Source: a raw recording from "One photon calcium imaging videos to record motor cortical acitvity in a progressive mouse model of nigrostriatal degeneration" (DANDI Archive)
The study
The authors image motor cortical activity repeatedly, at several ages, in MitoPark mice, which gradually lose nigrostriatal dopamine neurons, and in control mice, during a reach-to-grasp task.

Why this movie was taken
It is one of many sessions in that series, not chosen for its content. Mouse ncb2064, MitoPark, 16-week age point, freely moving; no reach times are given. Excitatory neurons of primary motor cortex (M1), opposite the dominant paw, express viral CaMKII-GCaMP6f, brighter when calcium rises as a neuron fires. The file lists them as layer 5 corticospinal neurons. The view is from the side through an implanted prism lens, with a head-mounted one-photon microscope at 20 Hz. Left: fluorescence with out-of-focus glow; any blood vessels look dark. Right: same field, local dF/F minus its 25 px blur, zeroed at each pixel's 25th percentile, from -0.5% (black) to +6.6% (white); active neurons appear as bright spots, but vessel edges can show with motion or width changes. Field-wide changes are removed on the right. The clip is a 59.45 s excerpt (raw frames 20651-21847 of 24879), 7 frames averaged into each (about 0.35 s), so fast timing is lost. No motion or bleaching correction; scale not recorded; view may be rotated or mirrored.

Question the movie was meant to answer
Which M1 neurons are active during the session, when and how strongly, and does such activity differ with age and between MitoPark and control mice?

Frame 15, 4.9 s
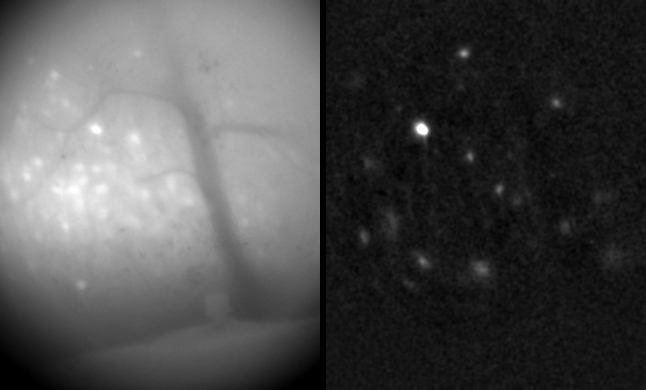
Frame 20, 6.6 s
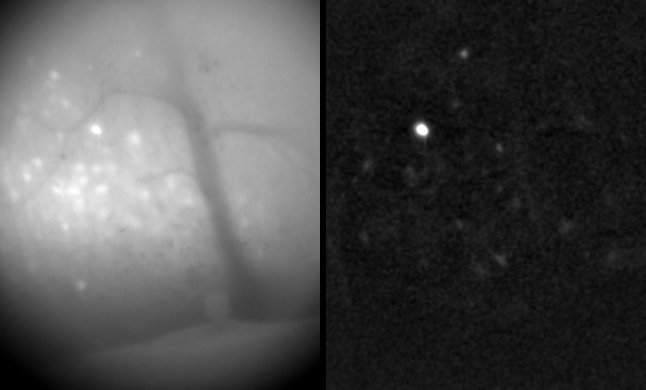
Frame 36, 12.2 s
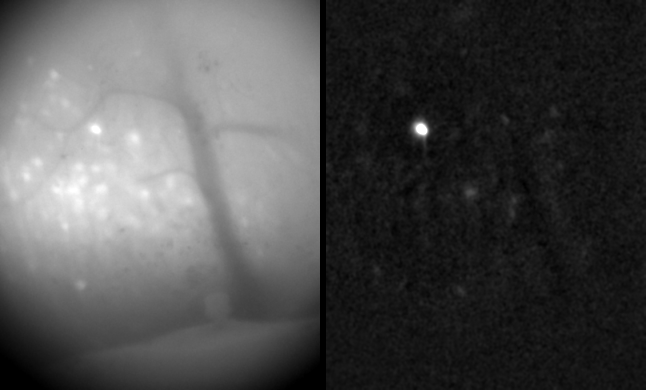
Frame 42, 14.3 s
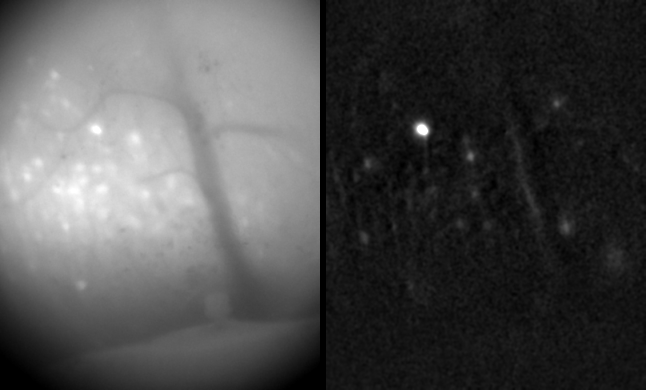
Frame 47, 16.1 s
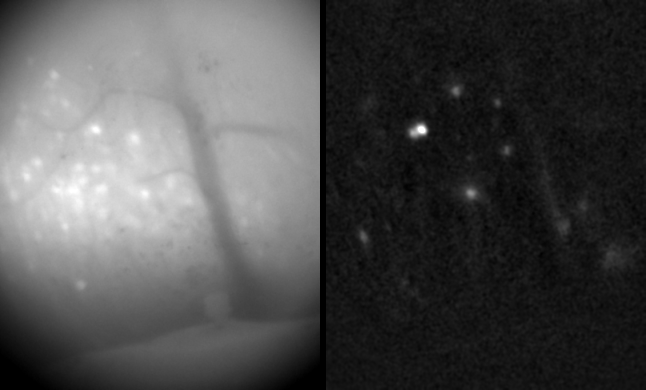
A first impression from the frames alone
The same small set of cells appears together again and again. Seen: by eye, compact or diffuse signals recur at nearly the same five sites at 4.9, 14.3-15.0, 18.5 and 25.2 s, and at least four of them at 49.7 s. Between these times the same sites are mostly dark or only partly active. The notes described each event as turnover of cells and did not link them. Inference: this could be a stereotyped ensemble replayed with a repeated action or state. The second neuron is strong in the first four events but silent at 49.7 s, so it would not be needed to recruit the set. Main alternative: 14.3, 15.0, 18.5 and 49.7 s contain tissue motion, and a repeated lateral or focal shift would light the same places. Against this, 4.9 and 25.2 s show little or no vessel outline. The sites were matched by eye after seeing the data, so chance matching must be tested.

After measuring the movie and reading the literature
Same motor cortex cells light up together repeatedly
In one minute of recording from the motor cortex of one parkinsonian mouse, the same five widely separated spots brightened together in three time windows, and partly in a fourth, far more often than chance; what drives them, perhaps something the mouse was doing, was not tested.

What drives these cells could not be tested: this file has no reach times or behaviour video, and only 59 s of about 20 min was available. What could be tested is whether five far-apart spots in motor cortex of one MitoPark mouse really brighten together repeatedly.

They do. After registration, motion regression and ring subtraction, all five sites were active at four of the five cited times (4.9, 14.3, 18.5, 25.2 s) and near baseline at 12.2, 33.6 and 40.6 s, with matching spot shapes (r at least 0.83). Mean pairwise correlation was 0.70, against 0.21 at the 99th percentile of shifted surrogates. The best quintet searched out of shifted data reached 0.65 at its 95th percentile and 0.76 at most, so the selection-corrected margin is narrow. The four times form three windows. The fifth, 49.7 s, is partial: B absent, C doubtful. Without it the second half-minute still correlates at 0.40, but no frame there has three sites strongly on.

Motion and focus are the main threat. Shifts stayed within 0.6 px and large shifts rarely coincided with the set. A new focus test partly went against the finding: a blur index correlated with the set at 0.55, and regressing shift and focus terms cut the correlation to 0.50 and erased three sites at 4.9 s. With pixels away from the brightest neuron the link dropped to 0.27 overall but stayed 0.59 in the first half. Yet the set was on at 25.2 s with no blur and dark at blurred frames such as 12.2 and 33.6 s, and frames of middling blur still gave 0.72. Injected blur or shift moved the sites by at most 0.34%, against 1.1-3.5% observed. A true axial shift revealing other cells cannot be simulated here, so I give this rival 10%.

The group is loose. B and E also fire alone, four further sources join, and no fixed order was found. D is diffuse and may not be a cell. The likeliest cause is a repeated movement or state, by inference; image-motion speed did not follow the set.

Co-active groups exceed surrogates in all five other movies, two of them controls, so nothing marks this as parkinsonian; recurring quintets passed in four of five, narrowly. At 18 weeks the four sites in view did not co-vary.

The nearest paper, the source itself, reports pairwise synchrony without a genotype difference and grasp-aligned clusters. Corticospinal ensembles are known elsewhere. What is left is one ordinary case followed event by event.

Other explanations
1. Motion or focus lighting the same places: about 10% (raised after new tests). For: the set correlates with a blur index, r 0.55 over the clip (null 97.5% 0.17), 0.52-0.65 in 0-30 s under three masks, and with the residual y-gradient term, r 0.50 (null 97.5% 0.27). Against: with quiet pixels away from the bright second neuron the whole-clip r is 0.27 and in 30-60 s it is 0.15-0.17; the blur index is about zero at the 25.2 s event and high at 12.2 and 33.6 s, when the set is dark; in the middle half of blur values r is still 0.72, with 12 frames at >=4 sites. Injected blur changed the sites by -0.34% at most, and always downward, and injected 0.3-0.6 px shifts by 0.32% at most with mixed signs, against observed peaks of 1.1-3.5%. Of 25 frames with |dx|>0.3 px, 2 had >=4 sites on and 20 had none. Image blur cannot mimic a real axial shift that brings new cells into focus, so this stays open.
2. Chance matching by eye: about 5% for the three windows, higher for 49.7 s. Few independent windows; the selection-corrected margin is narrow.
3. Shared scatter or neuropil: about 5%. Annuli flat at A, B, E; D's annulus follows it.
4. Internal replay without a behavioural driver: about 10%; untested.
5. Disease-specific hypersynchrony: about 5%. Both controls have co-active groups; the source paper finds no group difference in pairwise correlation.
Processing: the 25 px blur subtraction can create negative halos, so the -0.30 is weak evidence. I recomputed dF/F from the left panel, so the right panel's scaling did not produce the result. Seven-frame averaging cannot create fixed spots but hides order below 0.35 s and can make near-coincident firing look simultaneous. A 59 s excerpt of about 20 min could by luck contain a busy half-minute; the recurrence rate is not generalisable.

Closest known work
Nearest: PMC13252005 (opened, passages): same dataset, pairwise synchrony and grasp-aligned clusters. Left over here: one group followed over single events in one clip.
PMC10175564 (opened, passages): corticospinal ensembles and pairwise coactivation during precision pulls; tied to a trained pull, not a parkinsonian model.
PMC6757377 (opened, passages): spontaneous co-activation divides layer 5 corticospinal cells into ensembles; slices, no behaviour.
PMC8376248 (opened, passages): recurring coactive ensembles tested with circular-shift surrogates; layer 2/3 visual cortex, head-fixed.
PMC9732016 (opened, passages): M1 and S1 corticospinal activity during learning; suggests synchronised clusters.

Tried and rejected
Fixed firing sequence: half-rise times hinted at D/E early and B late, but cross-correlation lags were 0 or one frame. Image-motion speed as behaviour proxy: no correlation. First 18-week registration assumed no rotation and was wrong; redone. A sixth event at 58.8-59.1 s: weak, poor footprints; not counted. 'The second neuron is silent at 49.7 s, so not needed': true as measured (z 1.1) but uninformative, since it is at or near saturation almost throughout 0-28 s. First blur index was partly driven by the bright second neuron or other active pixels; repeated with masks that avoid it. The greedy best quintet served only as a selection bound; its members were not checked as cells.

